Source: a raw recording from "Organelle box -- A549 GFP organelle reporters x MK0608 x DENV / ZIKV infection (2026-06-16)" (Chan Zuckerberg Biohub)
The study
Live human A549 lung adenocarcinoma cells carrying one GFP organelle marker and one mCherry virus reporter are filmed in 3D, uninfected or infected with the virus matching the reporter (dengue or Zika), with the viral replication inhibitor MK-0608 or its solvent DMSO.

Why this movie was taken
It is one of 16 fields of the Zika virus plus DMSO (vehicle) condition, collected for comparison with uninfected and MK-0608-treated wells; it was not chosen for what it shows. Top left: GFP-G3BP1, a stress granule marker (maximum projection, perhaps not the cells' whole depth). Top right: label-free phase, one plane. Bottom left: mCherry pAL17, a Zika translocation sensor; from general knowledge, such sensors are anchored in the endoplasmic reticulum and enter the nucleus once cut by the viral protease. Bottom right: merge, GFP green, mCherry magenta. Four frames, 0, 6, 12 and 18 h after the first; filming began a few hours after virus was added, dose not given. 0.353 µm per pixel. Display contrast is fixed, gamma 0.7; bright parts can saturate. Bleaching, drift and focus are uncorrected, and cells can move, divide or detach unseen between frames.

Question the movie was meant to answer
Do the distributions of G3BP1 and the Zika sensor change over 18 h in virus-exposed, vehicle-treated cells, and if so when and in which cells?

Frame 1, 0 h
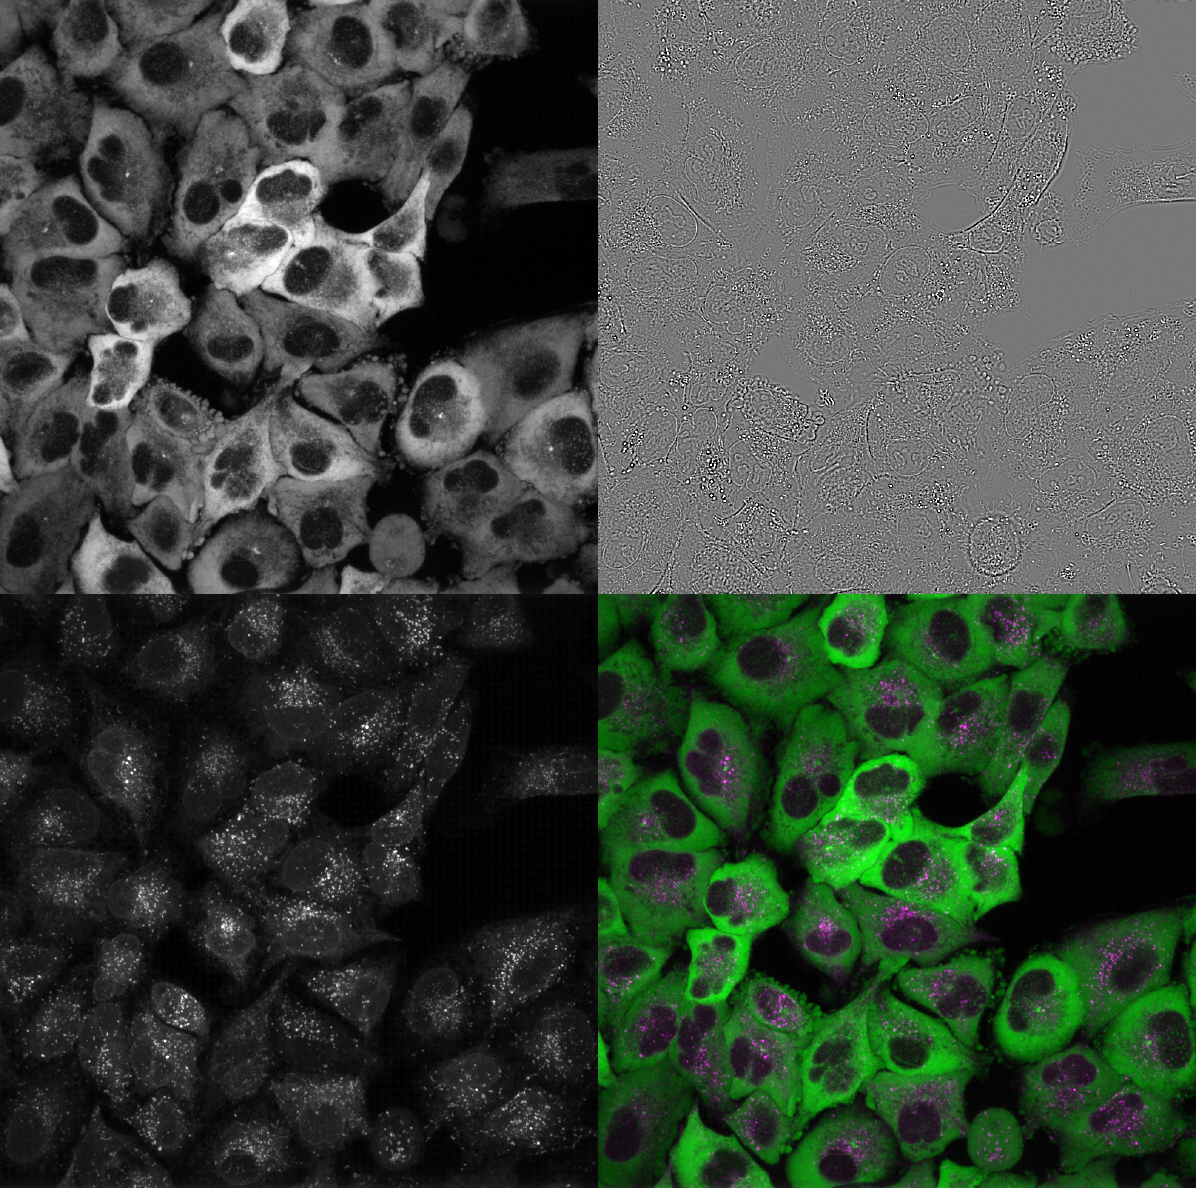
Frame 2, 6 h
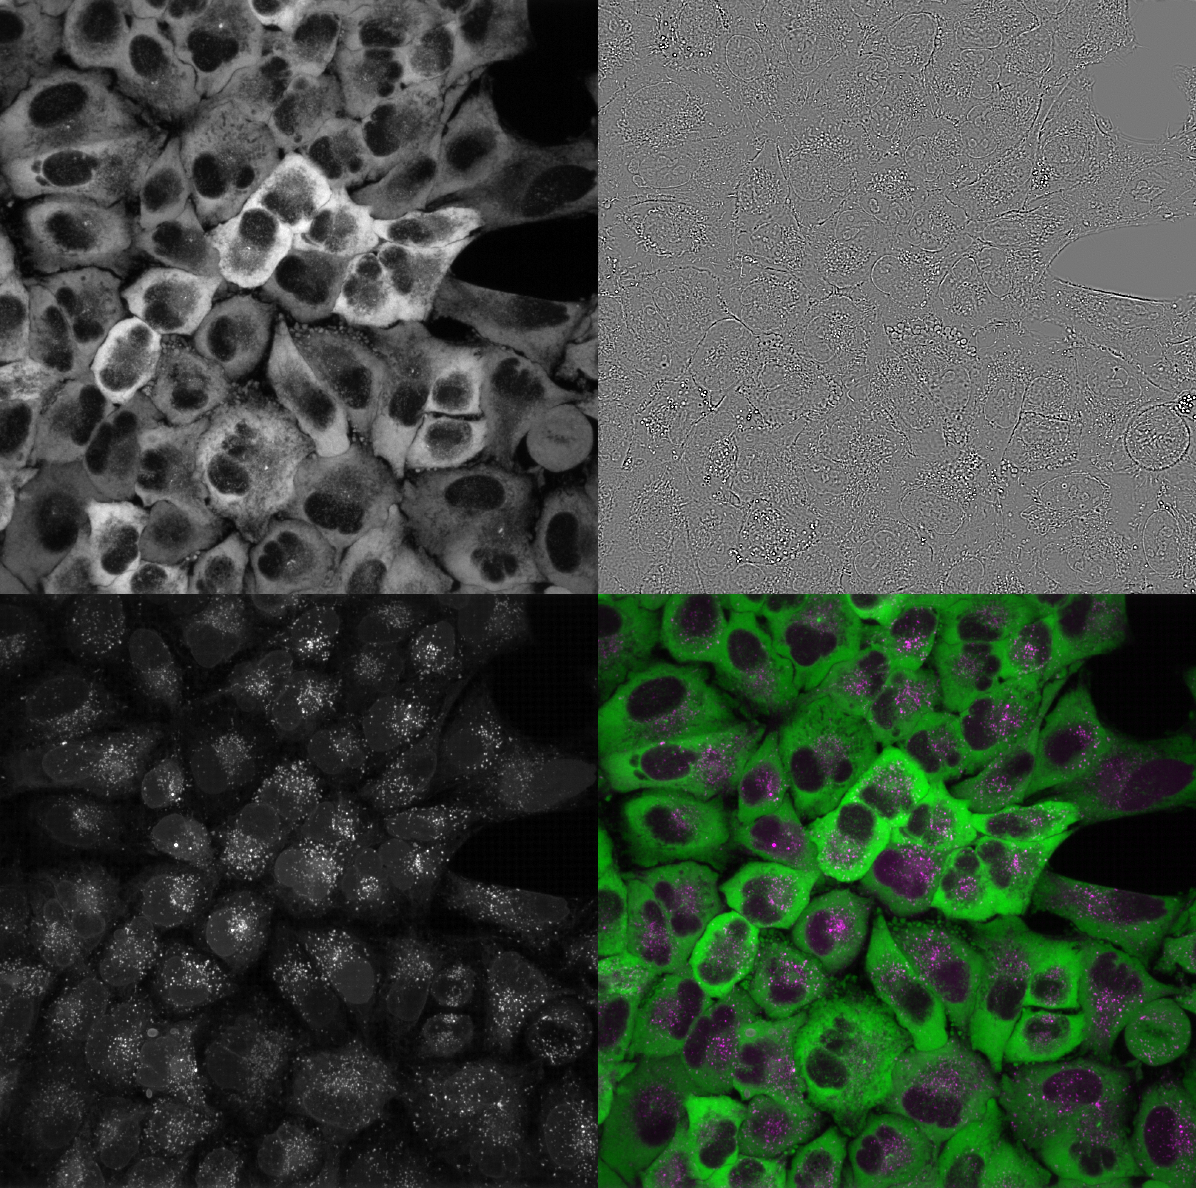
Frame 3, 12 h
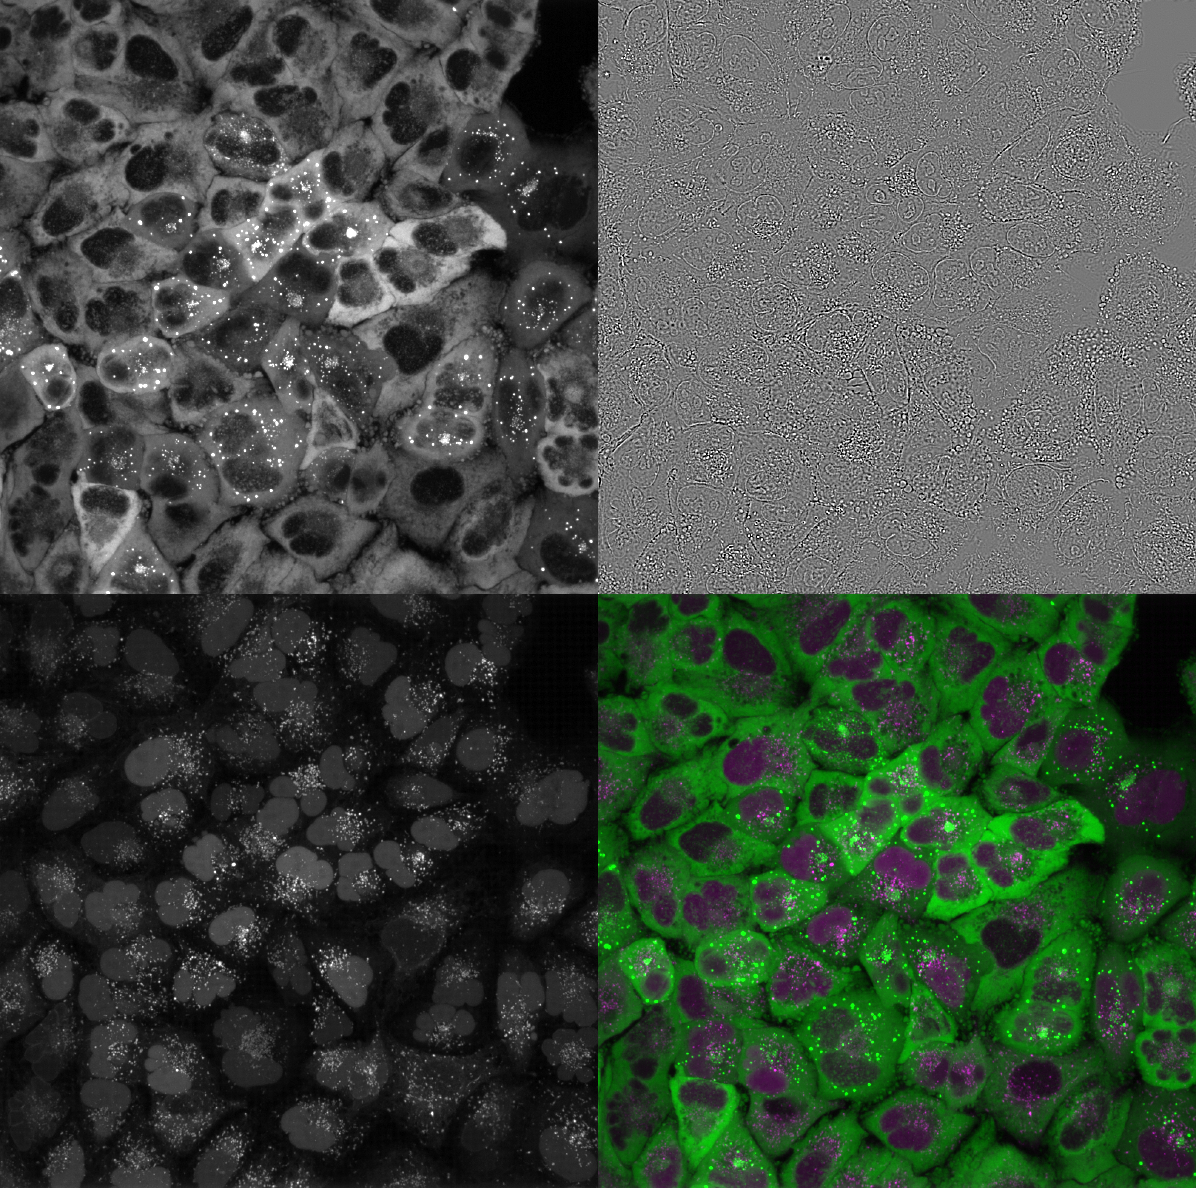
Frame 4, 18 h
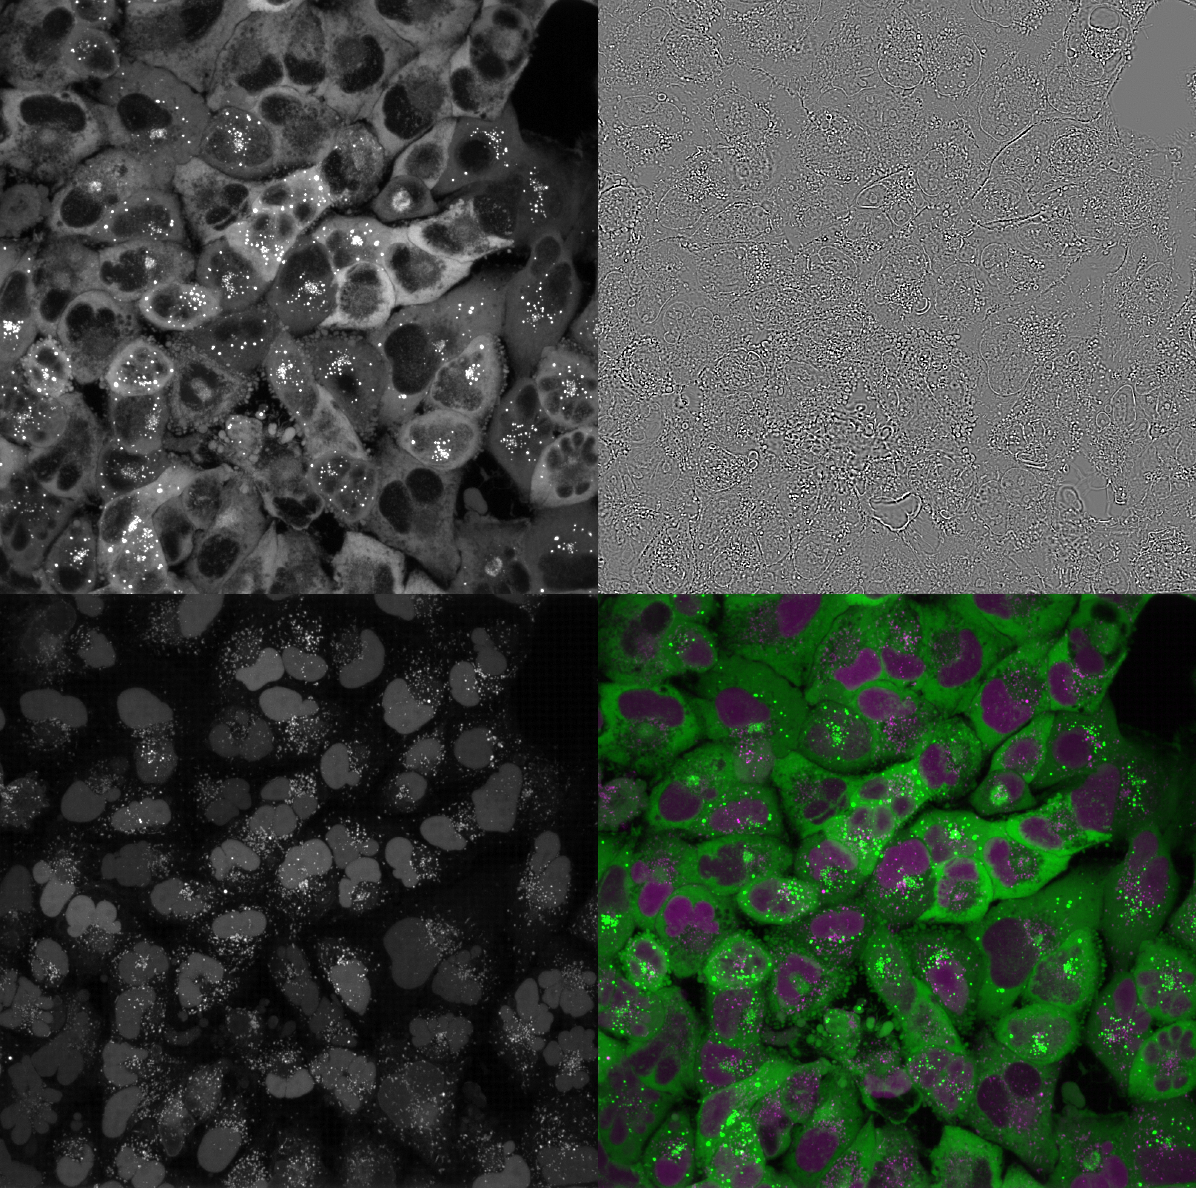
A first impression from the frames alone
Neighbouring cells with similar sensor cleavage differ sharply in G3BP1 condensation. Seen: many sensor-filled nuclei sit in smooth G3BP1 at 12 and 18 h, including some of the brightest expressors, while adjacent cells with filled nuclei are full of foci. The smooth cells are not randomly placed: much of the upper left is smooth at 12 h. Inference: protease activity and RNA sensing are separable steps with a cell-specific threshold. Smooth cells may shield double-stranded RNA better, carry more viral suppressor, lack PKR or RNase L activity, or simply be earlier in infection.

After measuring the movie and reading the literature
Zika-infected neighbours differ in forming G3BP1 granules
After a Zika infection sensor fires, some lung cells in one field fill with G3BP1 granules while neighbours with similarly bright sensor signal stay smooth; this cell-to-cell split resembles one already known for dengue, and the film only weakly shows that the delay itself varies.

The decisive tests, filming every 15-30 min, staining and PKR or RNase L knockouts, cannot be run on four frames, and my automatic version of the lag test was inconclusive. What follows is narrower than the first reader's claim.

Seen: nuclear filling by the Zika protease sensor and G3BP1 condensation are not locked together. In the main field 25 of 47 filled nuclei are smooth at 12 h and 19 of 47 have foci; at 18 h 26 and 35 of 64. All 3 further Zika+DMSO fields show it, from one well. The one uninfected field does not, and under MK-0608 12 of 14 late-filled nuclei are smooth. The foci detector is near zero in uninfected cells and at 0-6 h.

"Similar cleavage" holds at 18 h (0.115 against 0.118). At 12 h foci cells were brighter (p=0.03), which goes against it and points to stage. Diffuse G3BP1 did not differ at 12 h in the main field but did in C6_9, where foci cells were dimmer. Non-random placement is weak: positive in the main field, in none of 6 other comparisons with a strict threshold.

Does one fixed lag explain the split? Four hand-checked cells were filled at 12 h and still smooth at 18 h, so lag exceeds 6 h; one clean cell was unfilled at 6 h and full of foci at 12 h. That disfavours a fixed lag, but the short side rests on one cell. Automatic matching gave 17 of 41 long and 9 of 21 short lags, yet mismatched nuclei reproduce the smooth persistence and strict cuts remove the short lags. In favour of variability, the 6 h nuclear signal did not predict foci at 12 h. I put a variable lag at about 65% and fixed lag at 25%.

Could the projection make it? Hidden foci outside the stack are possible for single cells, but adjacent cells in one projection differ and the pattern persists over two frames. Territory averaging affects counts, not the visible split.

Cause is untested. Small round foci recall RNase L-dependent bodies in A549, reported in flavivirus infections including Zika; PKR granules, protein levels, dsRNA shielding and viral suppression are all open.

The phenomenon is known in kind: in fixed dengue-infected A549, some virus-positive cells activate RNase L and others do not, at viral RNA not significantly different. New here is only the live Zika pairing of sensor and G3BP1, with a tentative per-cell lag that I did not find in print.

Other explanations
1. Infection timing only, one fixed lag. For: foci follow filling; foci cells brighter at 12 h (p=0.03); smooth cells gain foci later; late MK-0608 cells smooth (12 of 14). Against: 4 long-lag and 1 short-lag hand-checked cells; 6 h signal not predictive. Filling onset is threshold-defined and depends on sensor expression. About 25%.
2. G3BP1-GFP expression threshold. For: C6_9 at 12 h differs in GFP, but in the opposite direction (foci cells dimmer, possibly a consequence). Against: equal medians in the main field at 12 h; bright cells in both classes. About 3%.
3. Imaging artefact. Maximum projection of partial depth could hide foci outside the stack, but adjacent cells in the same projection differ, and 4 hand-checked cells stay smooth at two times. About 3% for the main split; territory averaging does affect the counts.
4. Clonal or protein-level difference (PKR, OAS, RNase L, interferon) as a cause of variable lag. For: clustering in the main field. Against: clustering does not replicate under the strict threshold. Untested, about 30%.
5. Viral suppression of granules in some cells. For: reported for Zika in Huh7. Untested, about 25%. 4 and 5 are compatible with the main explanation.

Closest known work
Nearest: PMC8177694 (opened, passages). Dengue-infected A549, fixed: most DENV-positive cells activate RNase L, others do not, with DENV mRNA not significantly different. Same: response split uncoupled from viral load in the same cell line. Differs: dengue, GAPDH mRNA decay by smFISH, one time per sample. Left as new: Zika, live sensor with G3BP1 in the same cells, and a tentative per-cell lag.
PMC7008361 (opened): poly(I:C) in A549 gives small RNase L-dependent G3BP1 bodies, in 87% of WT cells; no virus.
PMC11234502 (opened): review; RLBs reported in dengue, Zika and West Nile infection; no per-cell lag in passages read.
PMC6613768 (opened): Zika in Huh7, 24 h, fixed; 1-25% of cells with granules depending on marker.
PMC10653888 (opened): Zika/DENV4 in A549, PKR-dependent p-eIF2α after 12 h, peak 24 h; no G3BP1 imaging in passages read.
PMC9640912 (abstract only): live protease-cleaved ER reporter for dengue; no G3BP1 mentioned.
PMC6675901 (not opened; cited): Zika production resists RNase L.

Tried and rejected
DoG and permissive blob thresholds for foci: scored cell edges and uninfected cells. mCherry-only nuclear segmentation: poor. Diffuse GFP loss as a switch marker: 18 h/6 h ratio 0.50-1.02 in 7 foci cells, 0.53-1.38 in 6 smooth; overlapping. Automatic 6 h tracking as proof of long lags: rejected, since smooth persistence matches the second-nearest null (18 vs 16 of 41). Short lags by the strictest cuts: 0 of 4-5. Cannot be run here: dsRNA, p-eIF2α or NS3 staining, knockouts, 15-30 min filming. Uninfected+MK-0608 not opened (limit of five).

